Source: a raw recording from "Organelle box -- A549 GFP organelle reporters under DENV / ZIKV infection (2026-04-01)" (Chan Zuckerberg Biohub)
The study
Live human A549 lung adenocarcinoma cells, each well carrying one GFP-tagged organelle marker (SEC61B, TOMM20, EEA1 or CLTA), were filmed in 3D on a spinning-disk confocal, uninfected or after adding Dengue or Zika virus, with two replicate wells per condition.

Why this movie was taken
It is one of 17 Zika fields with the SEC61B marker (wells A5 and A6; this is A5), collected alongside Dengue and uninfected fields for comparison; it was not chosen for what it shows. Left, grey: GFP-SEC61B, marking endoplasmic reticulum, as a maximum projection that may not span the cells' whole depth (gamma 0.7, fixed contrast; the brightest parts can saturate). Right, grey: label-free phase, one plane. 0.352 µm per pixel. Only 4 frames, at 0, 6, 12 and 18 h after the first; filming began a few hours after virus was added, exact delay and dose not given. No channel reports which cells are infected. Cells can move, divide or detach unseen between frames. No correction for bleaching, drift or focus was added.

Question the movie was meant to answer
Do the distribution and brightness of the endoplasmic reticulum marker, and the shape and number of cells, change over 18 h in a Zika-exposed well, and if so how?

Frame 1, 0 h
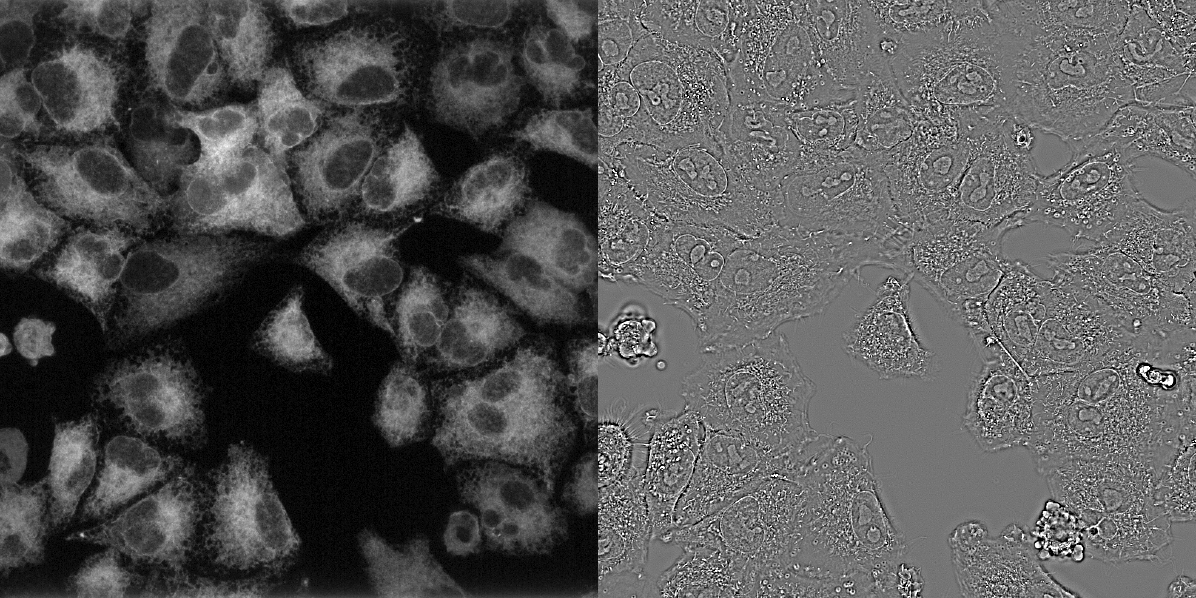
These A549 cells, a human lung epithelial tumour line, carry GFP-SEC61B, a subunit of the Sec61 translocon that threads newly made proteins into the endoplasmic reticulum (ER). The ER is one continuous membrane, running from the nuclear envelope through dense perinuclear ER to peripheral tubules. In other work, Zika translates its polyprotein on this membrane and remodels it into replication compartments, often gathered beside the nucleus (PMC8699624), while straining protein folding. The experiment asks whether ER organisation, cell shape and cell survival change as that program could proceed.

At this point, a few hours after virus addition, most cells look intact and well spread, forming a patchy monolayer around open substrate. Their ER is densest near the nucleus and loosens into a lacy network toward the edges, with the nuclear envelope outlined as a thin rim in many cells. Several cells contain paired or lobed nuclei. The population is probably proliferating: at the left edge a rounded cell with smooth ER and radiating retraction fibres looks mitotic. Marker brightness already differs between neighbours, probably from variable expression or cell thickness, so a dim or bright cell cannot be called infected. A few rounded, blebbed bodies suggest dying cells or remnants, but without knowing when they arose they cannot be blamed on Zika. No widespread ER collapse is visible, which fits early infection, few infected cells, or both.

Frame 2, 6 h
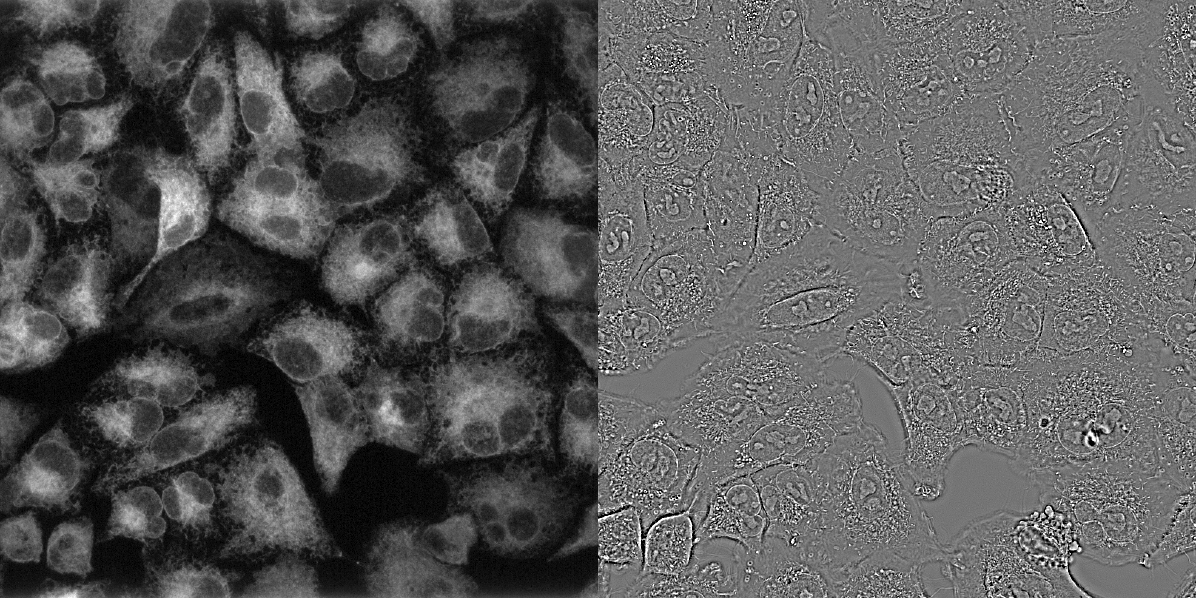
The cells remain motile and mostly well spread, and they have advanced into roughly two-thirds of the open substrate, which falls from about 15% to 4% of the field, with no net loss evident. Two small, smooth neighbours at the lower-left edge are probably recent daughters: a mitotic-looking rounded cell stood some 30 to 40 µm away at 0 h, though the division itself fell between frames. The blebbed bodies at the left edge of the gap have gone, probably detached. The one beside the lower-right gap is still attached and shows a compact GFP-SEC61B body with a darker interior, so it may be a long-lived blebbing cell rather than a dead remnant.

GFP-SEC61B still marks a lacy peripheral network and nuclear rims, so ER continuity appears broadly preserved. In more cells, however, dense ER sits to one side of the nucleus, often in the hollow of an indented or lobed nucleus. Zika can gather replication membranes this way in other work, but a few cells looked similar at 0 h, and migration also polarises the ER. One very bright, compact cell trails a long process, suggesting migration or retraction; its brightness may reflect thickness or expression.

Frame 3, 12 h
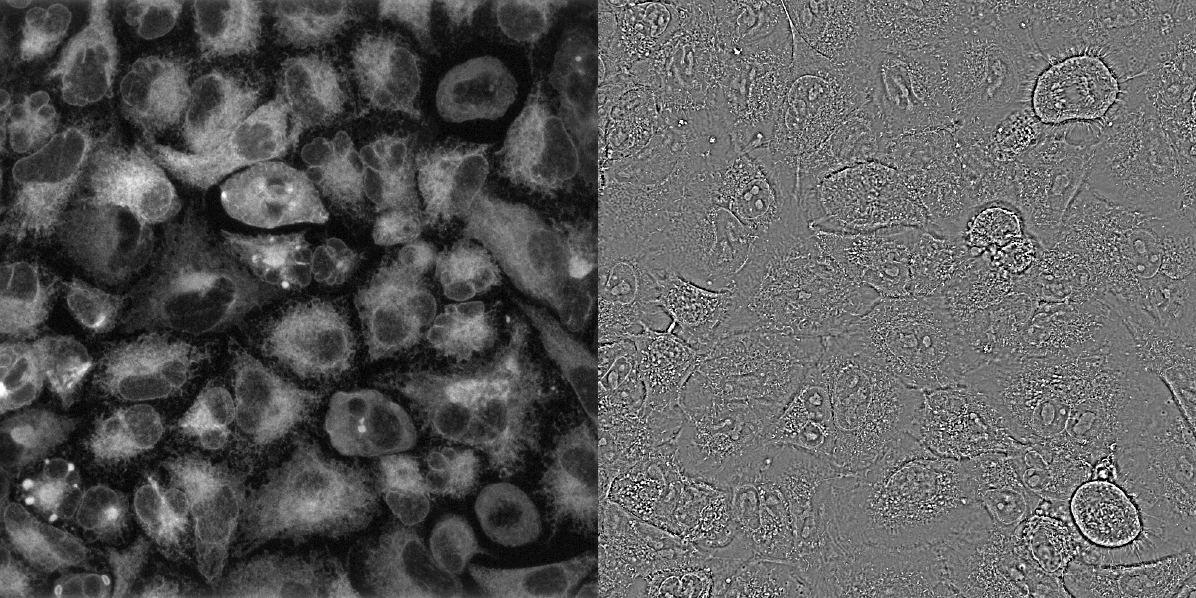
The ER is now reorganising in a subset of cells while the population keeps moving and dividing. The large dim cell at the centre-left, probably the same one as at 6 h, shows it best: its oval nucleus is now indented, and dense GFP-SEC61B fills the hollow. Elsewhere, bright compact foci and blobs have appeared and more nuclei are lobed. This fits Zika-type membrane gathering beside the nucleus, and the uninfected wells of the study show fewer such foci. Those wells are sparser and also contain some lobed nuclei with one-sided ER, so crowding or ER stress remain possible. Two cells in the middle of the field have sharp, smooth edges instead of a lacy periphery. The brighter one lacks a clear nuclear rim and has foci beside dark patches, much like a rounding, probably mitotic cell in an uninfected well, so it need not be stressed; the other keeps its dark nuclear profile and has lost its lacy texture.

Many neighbours retain normal networks, so the response is uneven. Two rounded cells with retraction fibres and smooth ER are probably in mitosis; one has two facing bands across a clear zone, as in anaphase. A pair of small, refractile, blebbed bodies right of centre looks to be dying, whereas the blebbing cell at the lower right has been there since 0 h. Migration, spreading and probably division have closed the open substrate, arguing against widespread loss.

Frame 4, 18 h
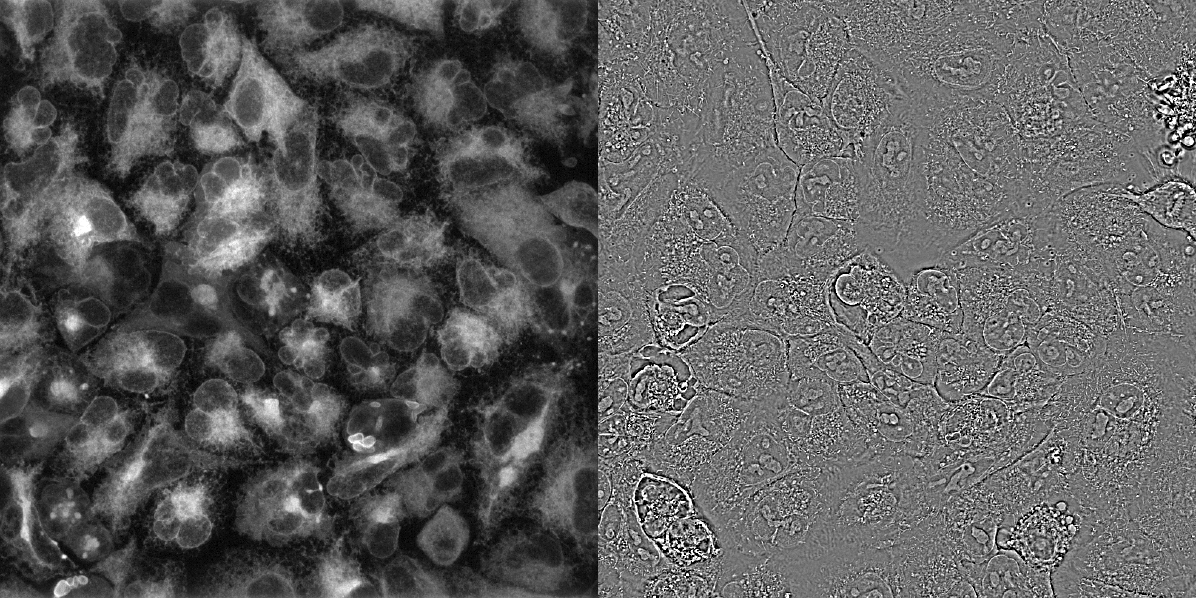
The ER is now concentrating beside the nucleus in more cells, at the expense of the peripheral network in the worst affected. The large dim cell at centre-left, probably the one followed earlier, has lost its lacy texture: GFP-SEC61B sits in a compact round mass beside dark nuclear profiles, with smooth, diffuse signal around it. A neighbour holds its ER as irregular clumps in a nearly dark cytoplasm. Where the smooth-edged cell right of centre lay at 12 h, a cell, probably the same one, now has almost no cytoplasmic marker and a cluster of very bright closed rings, so its ER seems to have collapsed into compact bodies or membrane around vacuoles. Elsewhere, lobed nuclei fold around dense central ER. In other cell types, Zika gathers most of the ER into one juxtanuclear compartment between 12 and 24 h after infection, with the nucleus bent around it (PMC8699624). Progressing infection is therefore plausible but unproven here; some uninfected cells also have multilobed nuclei, which can follow faulty mitosis.

Damage is clearer too, and it coincides with ER loss: refractile, granular cells at the left edge, lower left and centre keep only compact ER remnants in a dim cytoplasm, suggesting severe stress or death. A blebbed clump has also appeared at the upper-right edge. Yet the layer remains nearly confluent, and many cells keep normal networks. The two mitosis-like rounded cells are no longer round, probably having divided or respread.

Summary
GFP-SEC61B marks the ER, the membrane where cells make secreted and membrane proteins and where, in other work, Zika translates its polyprotein and builds replication compartments. At 0 h most A549 cells were spread around open substrate, with nuclear rims, dense perinuclear ER and lacy peripheral networks. By 6 h cells had covered about two-thirds of the gap, and dense ER sat to one side of the nucleus in more of them. By 12 h the gap had closed, two rounded cells looked mitotic, one with anaphase-like bands, and compact bright ER foci were much more common. By 18 h dense ER filled the hollows of indented or lobed nuclei in many cells. A few cells, including a large dim one at centre-left, had lost their lacy texture and kept ER in masses, clumps or rings. Several of these were refractile or granular, yet the layer stayed nearly confluent. Viral reorganisation of the ER is a plausible cause; crowding, general ER stress and marker overexpression could contribute.

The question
Partly answered. ER distribution changes: juxtanuclear concentration, hints of which are present at 0 h, becomes more common at 6 h, clear at 12 h and strongest at 18 h. Compact bright ER, at least about twice its local surroundings, rises from about 0.2% of the marker-positive area to 0.7, 1.3 and 1.9%. Average brightness of that area stays within about 5%, so the marker is redistributed rather than broadly gained or lost; saturation is negligible, but a maximum projection cannot separate thickness from density. Open substrate falls from about 15% of the field to nearly none, cells become more crowded and compact with more lobed nuclei, and their number rises by very roughly half, through immigration and probably division, despite some damaged cells.

In one field from the second Zika well compact ER reached about 1%, in a Dengue field about 2.5%, and in three uninfected fields 0.5% or less at 18 h. This supports an effect of virus exposure. The uninfected layers started much sparser, with 40 to 48% open substrate, and few fields were compared, so crowding is not excluded. A similar change with Dengue argues against a Zika-specific response, and no individual cell can be called infected.

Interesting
1. Nuclear lobing accompanies ER gathering. Dense ER often occupies the nuclear hollow, so membrane build-up or cytoskeletal forces may deform the nucleus. In other work the nucleus bends around the Zika compartment, whose organisation needs microtubules (PMC8699624), although another study found that ER clusters move inward without them (PMC10754076). The association is fairly clear, but causation is uncertain: some nuclei were lobed at 0 h and in uninfected wells, and some dark lobes could be vacuoles. Label DNA, lamin and viral envelope or NS3, image every 10 minutes, and perturb microtubules.

2. Marker-rich rings and compact bodies appear at 12 and 18 h, notably at the lower-left edge and in a right-of-centre cell at 18 h, where phase shows matching outlines. That cell was probably smooth-edged at 12 h. They could be ER whorls, which contain Sec61 under strong ER stress (PMC8026990), ER around vacuoles, or membrane in dying cells. Their presence is clear; their identity is not. Correlative electron microscopy, viral double-stranded RNA staining and uninfected cells at matched density would separate these.

3. Responses differ sharply between neighbours: some lose their network and become refractile while others keep it, and some cells enter mitosis. Asynchronous infection is one explanation, with moderate confidence in the heterogeneity and low confidence in its cause. A live infection reporter with single-cell tracking, across several doses, could test it.

